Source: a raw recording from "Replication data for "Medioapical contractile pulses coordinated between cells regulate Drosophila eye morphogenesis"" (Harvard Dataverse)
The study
The authors film the apical surface of the retina in intact Drosophila pupae, through the opened pupal case, during lattice remodelling. Each ommatidium has four central cone cells and two primary pigment cells, framed by secondary (edge) and tertiary (corner) lattice cells and bristles. The deposit covers wild-type eyes, laser ablations and Rho1-overexpressing eyes.

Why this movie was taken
It is one of several recordings in which a 740 nm two-photon laser was aimed at the medioapical actomyosin (mid-apical face, not the junctions) of one lattice cell, here a secondary one. The laser fired after the 5th frame, about 4 to 5 s (the paper gives 6 s). The target, inferred from the images, is about 43% from the left and 81% from the top. Wild type apart from reporters (inferred); age not recorded. Grey is Utr-GFP (F-actin; inferred); a second recorded channel was not deposited. Single optical plane, 68 frames, 1.0 s apart, 0 to about 67 s; 0.085 µm per pixel, field about 13 by 24 µm. Frames are lightly smoothed at fixed contrast; black borders are probably from drift correction, and brightness may change with bleaching or focus.

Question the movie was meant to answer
What, if anything, happens to F-actin and cell shape in the targeted lattice cell and its neighbours after the medioapical network is ablated?

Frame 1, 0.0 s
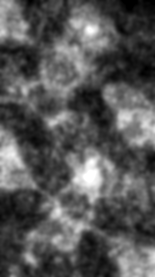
The pupal retina is an epithelium whose lattice cells are being shaped into a thin frame around each ommatidium. Each cell's apical face carries two actin pools: junctional F-actin along its contacts, and a medioapical actomyosin meshwork spanning the face between them. Lattice cells pulse their medial actomyosin from about 26 h after puparium formation [PMC12848579]; where myosin pulls on a meshwork anchored to junctions, the face and its contacts shrink, and when it relaxes they can lengthen again. Neighbours share those contacts, so one cell's contraction should load the next.

Ablating the medial network of one secondary cell tests whether it bears tension. If it does, the face should widen as the pull is lost, as happens in frog epithelium [PMC6424563], and the neighbours may deform or respond; actin may then be rebuilt.

Before the laser, the actin differences follow cell type as much as state. Broad actin-rich blocks at the field edges are probably cone-cell groups, and the dark bands around them primary pigment cells, so emptiness there need not mean a relaxed phase. The most intense compact patch, just above the target, is probably a bristle group at a lattice vertex rather than a medial pulse. The target area holds a moderate, patchy meshwork, with clumps near a thin contact that runs to a vertex. Many borders are faint, so medial actin dominates this plane and exact cell outlines, including the target's, remain uncertain.

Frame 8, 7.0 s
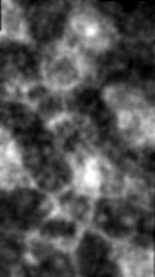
The laser has removed the Utr-GFP-labelled medial meshwork from part of the targeted secondary cell, and the surrounding apical actin gives way outward. The patchy network persists through 4 s, then at 5 s a dark, elongated gap nearly 3 µm long and about 1 µm wide replaces it. By 7 s the gap is darker and about 1.2 µm wide. Actin clumps above and below survive, as does the contact beside it, so the damage looks local and the cell has not obviously ruptured.

Compared with before the cut, the clump above the gap and the vertex beside it have each moved away from it by roughly 0.2 µm. Actin all round the gap is displaced outward by about 0.1 µm on average, whereas similar regions elsewhere show no such spreading. The medial network was therefore probably under tension and holding these margins together. The recoil is small, so surviving actin, junctions and viscous drag probably share the load. Clearing of medial haze could exaggerate the shift next to the gap, but a vertex about 3 µm away also moves. GFP bleaching could darken the gap but would not push its surroundings apart.

Neighbours yield without a visible actin surge; the dense patch above is unchanged.

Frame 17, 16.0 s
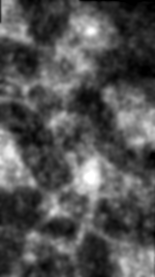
The targeted secondary cell keeps relaxing and does not rebuild its medial meshwork in the 11 s after the laser. The actin-poor gap deepens and widens steadily, from about 1.2 to 1.5 µm across its short axis, and its area grows from roughly 2.2 to 3.1 µm². The clump above it and the vertex beside it continue to move outward, more than comparable regions elsewhere. A quick first displacement followed by slower spreading is what a tensed, viscous meshwork would do when cut, with the remaining actin and neighbours carrying the load. Ongoing filament loss at the margin could add to the widening. Simple bleaching is a poor explanation, because the surrounding cell edges move.

The contact running from the dense patch to the nearby vertex becomes clearer and slightly brighter by 16 s. It may be reinforced as it is stretched, or less obscured by medial actin; the movie cannot tell these apart. The dense patch itself keeps its size and core. About 13 µm away, a ring-shaped actin patch keeps its dim centre with only patchy changes, so no tissue-wide reaction to the cut is visible.

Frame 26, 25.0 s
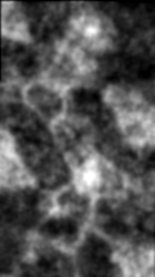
The targeted secondary cell is still relaxing about 20 s after the laser, and shows no repair. Its actin-poor gap grows from about 3.2 to 3.9 µm² and now measures about 3.3 by 1.6 µm. The clump above it and the vertex beside it drift further outward, each 0.2 to 0.3 µm beyond where they were just after the cut. The spreading is slower than before, as expected if the cut face is settling toward a new balance with its junctions and neighbours. The bordering actin flickers, but no inward flow or new meshwork is evident, so filaments were probably lost locally without rapid reassembly.

The dense patch above the target stays in place, so the cut has triggered neither its collapse nor a surge. The contact from it to the vertex remains brighter than just after the cut, a possible local junctional response. Farther away, contacts around a small cell and its lower neighbour also become sharper from about 18 s, as the actin clump beside them thins. Medial actin may be dispersing there and unmasking junctions, or focus may have shifted slightly toward them. Because sharpening also occurs this far from the cut, the brighter contact beside the target is weak evidence of transmitted tension.

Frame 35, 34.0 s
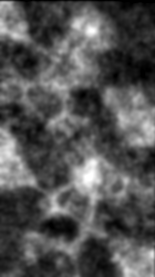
The targeted secondary cell has not refilled its lost meshwork about 29 s after the laser, and the gap continues to open, more slowly. It is darker, rounder and more sharply bounded, growing from about 3.9 to 4.4 µm² and from about 1.6 to 1.8 µm across its short axis. Actin above it gathers into a brighter rim and a clearer junction with the contacts there. That rim and the vertex beside the gap now lie roughly 0.3 µm farther out than just after the cut, so the margins of the face have moved and the gap is not merely fading. Within this interval the outward motion is close to the background motion of the tissue, which suggests that most of the released tension has been spent. Some local filament loss may still contribute.

The dense neighbouring patch persists, while beside it F-actin resolves into a small ring from about 30 s, probably local rearrangement. Farther away, the small cell's sharp contacts blur again and a diffuse actin patch forms beside its lower vertex. The earlier sharpening there was therefore transient, consistent with medial turnover or slight focus change rather than lasting junctional reinforcement after the cut.

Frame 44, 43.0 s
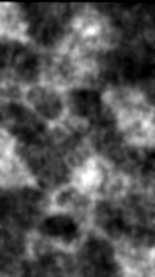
The targeted secondary cell has still not rebuilt its medial meshwork about 38 s after the laser, and its actin-poor gap goes on widening slowly. The gap grows from about 4.4 to 4.8 µm² and approaches 2 µm across its short axis, while its length stays near 3.4 µm. The actin clump along its upper margin has retreated about 0.4 µm since just after the cut, so the margin itself is moving. In this interval, however, the spreading of the wider surroundings cannot be separated from ordinary tissue motion. Actin along the rim rearranges without invading the gap, so local reassembly still seems blocked or very slow.

The small actin ring beside the dense patch persists, and the outer part of the patch dims slightly while its core stays. The contact running down from it stands out less, because actin beside it rises as its own signal slips back; its earlier brightening was therefore not a lasting reinforcement. Farther away, the curved band in a broad medial patch disperses by about 37 s, and the small cell's lower-left contact sharpens again. Such continuing turnover far from the cut makes the nearby actin changes poor evidence for a specific response to it.

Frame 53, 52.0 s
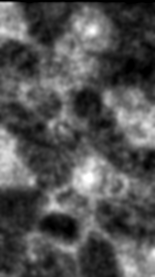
The targeted secondary cell still has not rebuilt its lost meshwork about 47 s after the laser, and its relaxation is nearing its end. The gap reaches about 5 µm² and just over 2 µm across its short axis, twice its width at the first frame after the cut. The clump above it now lies about 0.5 µm, and the vertex beside it about 0.4 µm, beyond their positions just after the cut; a more distant vertex has followed by about 0.3 µm. The apical face has therefore given way together with its neighbours' contacts, instead of the gap opening only within a fixed outline. The cell also bounds the gap with a clearer actin rim. F-actin along the lower edge sharpens into a nearly continuous band, probably by local reorganisation, though a slight focus shift toward junctions could contribute. The band does not move inward as a closing ring would.

The dense neighbouring patch keeps its bright core, and the small ring beside it persists. Far from the cut, the uppermost actin patch becomes rounder around a steady core while the small cell's lower-left contact fades again, consistent with continuing turnover rather than a coordinated wound response.

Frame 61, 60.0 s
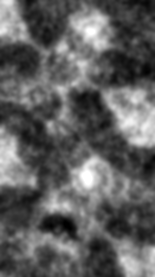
The targeted secondary cell has stopped relaxing by about 54 s after the laser. From 53 to 59 s its actin-poor gap holds at about 5.2 µm² and just over 2 µm across, its margins no longer move outward, and no meshwork returns. The face seems to have reached a new balance, with junctions and surviving actin bearing the load. The small cell between the dense patch and the gap, meanwhile, slowly fills with F-actin, which could be a neighbour's delayed response or an ordinary pulse.

At 60 s the whole field changes in one frame. Utr-GFP is about 14% brighter everywhere, patches and borders far from the cut are altered, and the image differs from the previous one by as much as nearly half a minute of earlier remodelling did. A sister recording has a similar jump. The cells did not do this in a second: recording was probably interrupted or reset, with an unknown gap in time and perhaps a new focal level. Actin now intrudes into the gap's lower side, leaving a dark arch of about 4.5 µm². That could be partial rebuilding during unrecorded time, or a slightly different apical plane, and should not be timed from this frame.

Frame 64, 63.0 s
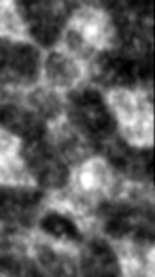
The targeted secondary cell still lacks a rebuilt meshwork, but its actin-poor gap is smaller than before the break in the recording. By 63 s on the label it is an elongated, slanting dark area of about 4.3 µm², roughly 3.6 by 1.6 µm, with a small, weak punctum inside. The punctum appears in consecutive frames, so it could be a small actin nucleus or remnant, but it does not grow into a network. The gap's deepest part stays nearly empty.

Elapsed time is now uncertain. The field remains brighter than before 60 s, and each frame differs from the last by several times more than earlier frames did. The cells have probably not accelerated all at once; frames are more likely spaced further apart, or focus is drifting. The smaller gap could therefore reflect partial closure over longer than the labels suggest, or a changed plane.

Elsewhere, the small cell between the dense patch and the gap is now filled with F-actin, so its former dark centre is lost. The uppermost patch shows a small actin-poor hole beside its stable core and the cell below it is clearly outlined, while a thin contact above the dense patch fades. None of this can be tied to the cut.

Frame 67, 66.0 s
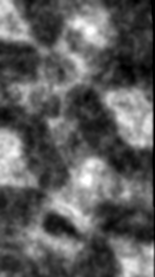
The targeted secondary cell still has no medial meshwork in the core of the gap, but the gap is now closing in. It shrinks from about 4.2 to 3.5 µm² over these three frames, shortening to about 3.2 µm and narrowing to about 1.5 µm. F-actin along its upper side becomes more ordered: diffuse clumps resolve at 65 to 66 s on the label into one or two streaks running parallel to the gap toward the vertex. Filaments may be bundling along a contracting margin, or a contact may be coming into view as medial haze clears or focus shifts. With the frame spacing uncertain since 60 s, no closure rate can be given, and the wider surroundings do not clearly move inward, so this is not yet a demonstrated repair ring. The punctum inside fades by 66 s, which argues against it seeding a new network.

The dense neighbouring patch keeps its core, though it looks smaller. Farther away, the small cell's left contact blurs while F-actin on its right forms a curved band, and the uppermost patch's actin-poor hole becomes less distinct. These changes show no visible coordination with the cut, and each frame may span several seconds of turnover.

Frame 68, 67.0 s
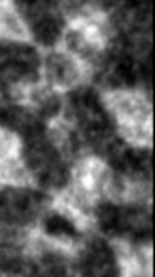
The targeted secondary cell ends the recording with its medial meshwork still missing from the core of a shrinking gap. The gap is now about 3.2 µm² and 3.0 µm long, continuing the fall from about 4.5 µm² at 60 s on the label, mostly by losing its end toward the vertex. This is a trend across the last frames, though slow closure and focal drift could both produce it. The paired streaks above it blur back into a clumpy band.

The dense neighbouring patch keeps its core, while the small distant cell's outline and the uppermost patch's hole sharpen again, consistent with local turnover or slight focus change.

Over the whole movie, the cut removed medial F-actin, the surrounding margins recoiled by roughly 0.2 µm at once, and the gap doubled its width over about 45 s before levelling off. The medial network therefore probably helped hold the face under tension, with surviving actin and junctions limiting the opening. No coordinated neighbour response is clear. Whether the later shrinkage is repair remains open, because the recording is discontinuous at 60 s, its timing after that is uncertain, and cell outlines are incomplete.

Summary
Pupal lattice cells balance actomyosin spanning their apical faces against F-actin at shared contacts, so medial contraction can shrink a face while relaxation or neighbouring tension can widen it. From 0 to 4 s, the targeted secondary cell has a moderate, patchy medial meshwork; the empty faces beside it are probably primary pigment cells and the most intense patch a bristle group. At 5 s, the laser leaves an actin-poor gap nearly 3 µm long and about 1 µm wide, and its surroundings move outward by 0.1 to 0.2 µm. The gap then deepens and widens steadily to about 5 µm² and 2 µm across by 50 s, and holds until 59 s without refilling. At 60 s the recording is discontinuous: the whole field brightens and each later frame differs several times more from the last, so elapsed time and focal plane are uncertain. In those last eight frames the gap shrinks from about 4.5 to 3.2 µm² and actin streaks form above it. Elsewhere, contacts sharpen and fade and medial patches rearrange throughout.

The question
The movie largely answers it for the first minute. Ablation depletes medial F-actin in the target, and the margins recoil: the clump above the gap and the vertex beside it shift at once and then drift a further 0.5 µm or so, well beyond motion in comparable regions. The face therefore probably relaxes because its medial network bore tension, quickly at first and then slowly. In frog epithelium, the apical face also opens after medial ablation [PMC6424563]. Two of three sister secondary-cell recordings show slow spreading above their own background; the third is unclear. The full outline of the target is not visible, so the gain in apical area is not measured. Neighbours' contacts are displaced, but no rapid, coordinated actin response appears, and without a mock-ablated control slower local changes cannot be attributed to the cut. Myosin and tension are not visible.

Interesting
1. The small cell between the dense patch and the gap keeps a dark centre until about 35 s, then slowly gains F-actin, and is filled after the break at 60 s. It could be a delayed neighbour response or an ordinary pulse. The gain before 60 s is modest but real; its cause is not known. Compare many ablated and mock-targeted cells, with a junction marker and myosin reporter.

2. Two dense patches, one near the target and one uppermost, keep bright cores throughout. Similar spots at lattice vertices persist for minutes in sister recordings, so bristle groups are more likely than medial pulses. Cell-type markers and z-stacks would test this, and show whether a stiff bristle group limits the recoil.

3. The gap shrinks over the last frames while streaks align along its upper margin. This could be the start of repair by a contracting margin or a drifting focal plane; confidence is low. Three sister recordings still show a gap at about 150 to 180 s, so repair is not generally fast. Continuous z-stacks at a fixed interval would decide.

